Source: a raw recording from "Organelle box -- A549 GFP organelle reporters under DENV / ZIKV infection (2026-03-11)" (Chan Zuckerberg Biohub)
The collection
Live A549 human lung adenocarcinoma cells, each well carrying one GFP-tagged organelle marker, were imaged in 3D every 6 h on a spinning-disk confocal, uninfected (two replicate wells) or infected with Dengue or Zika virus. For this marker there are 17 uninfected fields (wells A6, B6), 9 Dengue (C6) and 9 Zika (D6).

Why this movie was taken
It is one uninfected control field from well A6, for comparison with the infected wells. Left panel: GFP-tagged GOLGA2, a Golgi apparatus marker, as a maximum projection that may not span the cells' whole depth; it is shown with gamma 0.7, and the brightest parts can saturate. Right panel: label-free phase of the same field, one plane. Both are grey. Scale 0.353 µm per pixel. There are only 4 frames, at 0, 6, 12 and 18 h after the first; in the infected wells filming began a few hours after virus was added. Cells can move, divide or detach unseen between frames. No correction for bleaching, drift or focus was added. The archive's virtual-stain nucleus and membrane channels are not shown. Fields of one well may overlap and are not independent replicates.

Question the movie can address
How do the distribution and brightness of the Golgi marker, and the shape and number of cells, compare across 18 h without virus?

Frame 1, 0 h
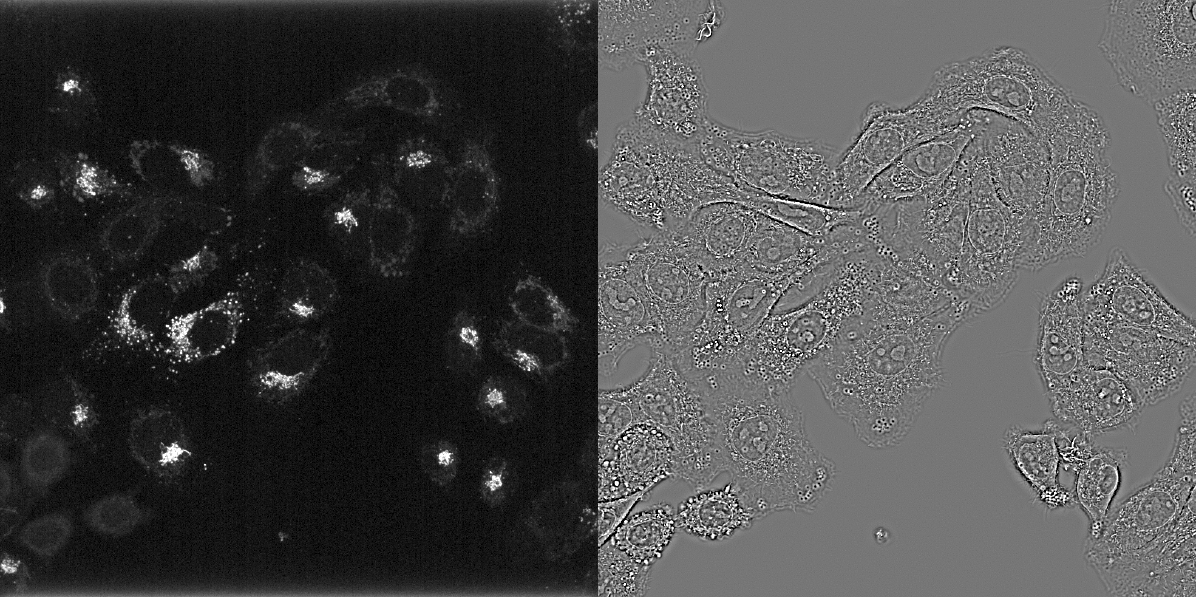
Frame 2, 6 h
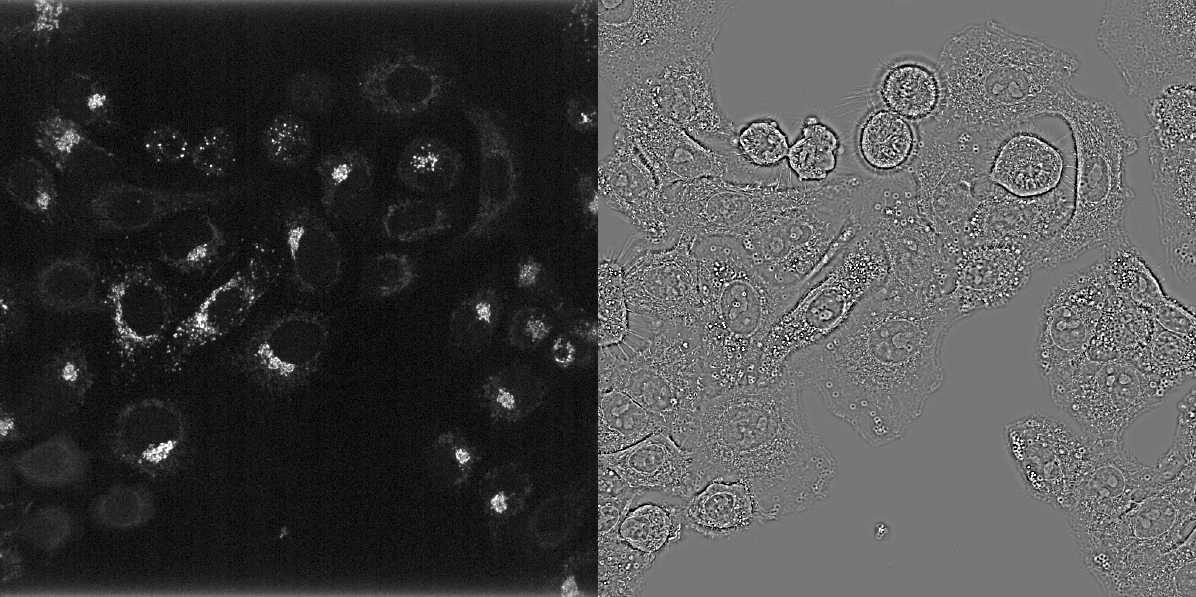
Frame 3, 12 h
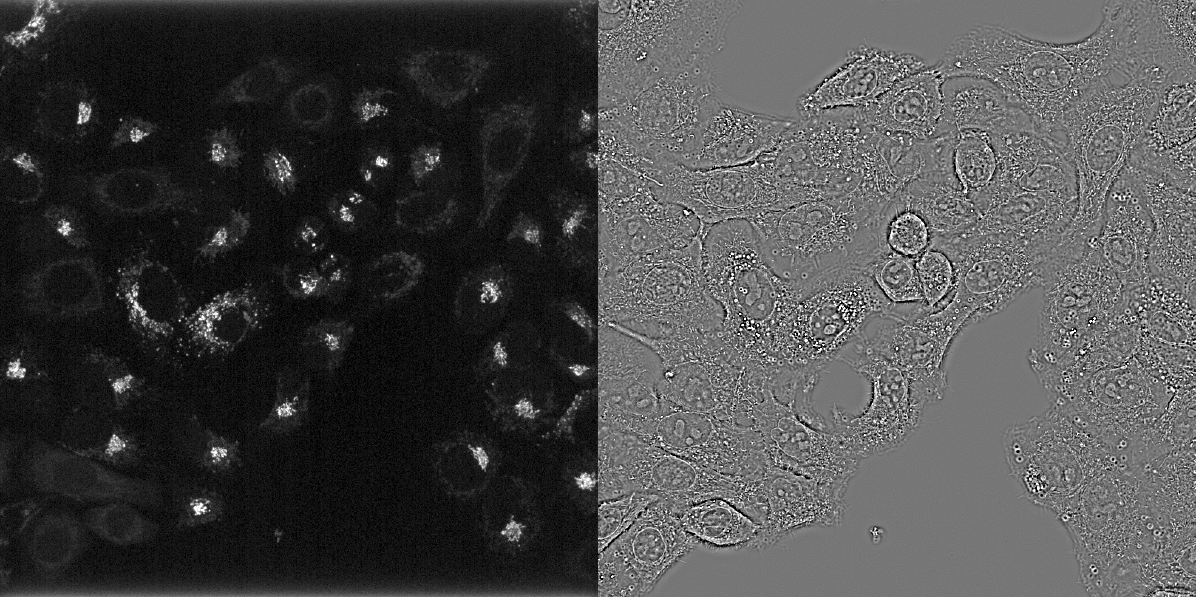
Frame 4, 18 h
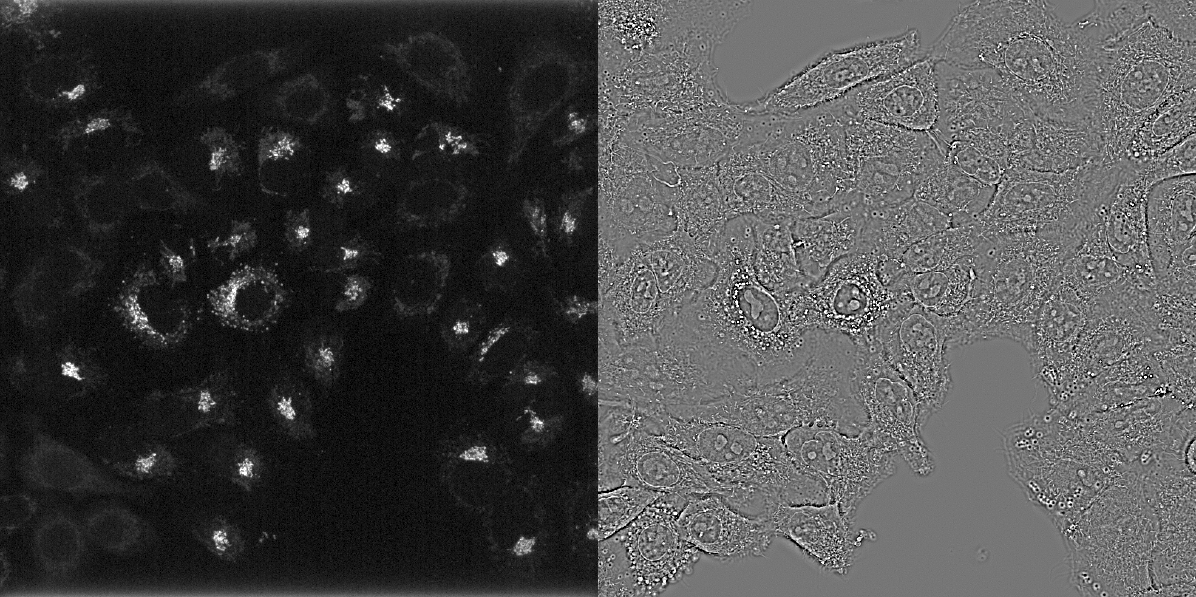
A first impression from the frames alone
Two adjacent interphase cells keep a dispersed Golgi marker for 18 h without visible division. Seen: both cells stay flat with intact nuclei and many separate bright GOLGA2 puncta at all four times, while most bright neighbours hold one compact cluster and several regions turn over by division. Known: mitotic dispersal is normally reversed soon after division, so a mitotic phase does not explain this. Inference: a shared, stable defect, such as microtubule or dynein failure, DNA damage, high tag expression or a fault inherited by sister cells. It matters for the infection comparison because such cells in infected wells could be miscounted as virus-induced fragmentation.

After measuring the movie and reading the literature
Two uninfected cells keep a scattered Golgi marker
In one virus-free control field, two neighbouring cells kept a bright Golgi marker spread as many dots beyond a central cloud at four times over 18 hours without a visible division, but the dots drew inward and brightness explains part of the contrast with other cells.

What cannot be tested comes first: there is no second Golgi marker, 3D stack, tubulin or damage stain, lineage or dense time-lapse. Cause, ribbon continuity and the identity of the dots are open.

Seen: two neighbouring cells in one of four uninfected fields are flat, have one intact nucleus and carry separate GFP-GOLGA2 dots around a dense juxtanuclear cloud in all eight cell-frames. Neither visibly divides. Round, scattered cells elsewhere at 6 h are followed by compact clusters in that region at 12 h, so ordinary mitotic dispersal does not explain the pair at the sampled times.

How unusual are they? A whole-cell screen of 514 cell-frames places 7 of the pair's frames among the 12 with at least 35 spots; the rest belong to Dengue field 0. A matched window is less striking. The right cell stays extreme, 31-49 spots against a largest other uninfected value of 37. The left, 24-41, is only in the upper tail: 29 of 369 other uninfected cell-frames reach 24. Spot number rises with brightness (rho 0.53), and both cells are bright, although brightness-matched cells have a median near 21. Spot number also fails to separate visible mitotic scatter (13-19) from compact clusters (11-23), so the images and spatial spread carry the claim more than the count.

The pattern changes. Spots beyond 14 µm from the nuclear centre fall from 32 to 12 and, after a rise, from 24 to 12, while near-nuclear counts hold. This may follow cell shape. It is not general: a similar cell in Dengue field 0 stays at 56-62 spots. That cell is punctate from its first frame, and a dimmer one in Zika field 6 fades; neither can be assigned to virus.

The best reading is the broad tail of interphase Golgi shape, made more visible by bright marker expression. The granular look suggested stress, but granularity does not predict spots (rho 0.07). Nor do dots sit on phase granules more than in ordinary cells, although lysosomal dots remain possible. Maximum projection can split or join structures in depth, and 6 h gaps can hide brief changes. A stable, inherited defect is not supported.

The record has no paper. The nearest opened result is dispersed GM130 in senescent fibroblasts; S/G2 extension and DNA damage or microtubule loss also change interphase Golgi. What remains new is small: two uninfected A549 cells with this pattern at four times, a caution for scoring Golgi fragmentation in the infected wells.

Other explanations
1. High tag expression altering the Golgi or only its visibility (about 20%). For: rho 0.53 of spots with brightness; both cells bright. Against: brightness-matched cells have a median near 21 spots, and a cell of total 269 has 17; no nuclear droplets as reported for overexpressed GFP-GM130.
2. Long S/G2, Golgi extended around the nucleus (about 10%). For: juxtanuclear arc and partial ring; described in RPE1. Against: dots far from the nucleus, no mitosis seen in 18 h.
3. Dots are not Golgi: lysosomes, autophagic bodies, autofluorescent granules (about 10%). For: granular phase, no co-stain. Against: association with phase-bright spots (left z 0.9-2.0, right z 1.6-3.6) is no stronger than for marker spots elsewhere (contrast 2.5-15 against 9-21); three granular lower-left cells have 0-1 spots, but diffuse GFP. One phase plane against a GFP projection makes this a weak test.
4. Display, focus, saturation or mitosis as the whole cause (<1%): neighbours crisp in the same frames; cells flat.
5. Virus in the control well: labelled uninfected; no per-cell test.

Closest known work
Nearest opened: PMC4661525 (passages): GM130 compact in young, dispersed in old (senescent) TIG-1 fibroblasts. Same: non-mitotic, virus-free GM130 dispersal. Differs: fixed fibroblasts with senescence evidence. Left as new: only that two A549 cells show it at four times over 18 h, without cause.
PMC7290758 (opened by passages): live RPE1; Golgi compact in G1, extended around the nucleus in S/G2. Differs: perinuclear ribbon spread, not distant dots at all four times.
PMC4595774 (opened by passages): review; DNA damage (GOLPH3/MYO18A) and nocodazole disperse the Golgi. Differs: no such treatment recorded here.
PMC7160038 (opened by passages): overexpressed GFP-GM130 forms mainly nuclear droplets. Differs: dots here are cytoplasmic.
PMC8648732 (opened by passages): Dengue/Zika give diffuse GM130 in BHK-21 and Vero; mock cells dotted near the nucleus. Differs: infected, other cell lines.
PMC6972958 (abstract only): GM130 degradation and Golgi dispersal in stress.

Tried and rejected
Unequal-window comparison: replaced by matched windows, which cut the contrast and left the left cell in the upper tail.
Spot number as a dispersal detector: fails on visible mitotic scatter (13-19), so kept only as a description.
Automated radius of gyration and largest fragment: merged neighbours top the ranking.
Granule association as autofluorescence evidence: ordinary Golgi cells show it too; dropped.
Granularity as a predictor: rho 0.07; dropped.
Contraction as a general rule: one DENV_0 cell stays at 56-62 spots, the other goes 44, 35, 30, 33, ZIKV_6 54 to 26; dropped.
Sisterhood: pair already adjacent at 0 h. Virus effect: infection unmarked. All 17 uninfected fields: only 4 could be opened.
Raw-data processing: a maximum projection flattens depth, so dots at different heights or a ribbon edge may look separate or joined; it affects all cells alike but cannot show ribbon continuity. Down-sizing and gamma affect spot counts; counts were linearised for gamma. Four excerpts 6 h apart can hide brief re-gathering.

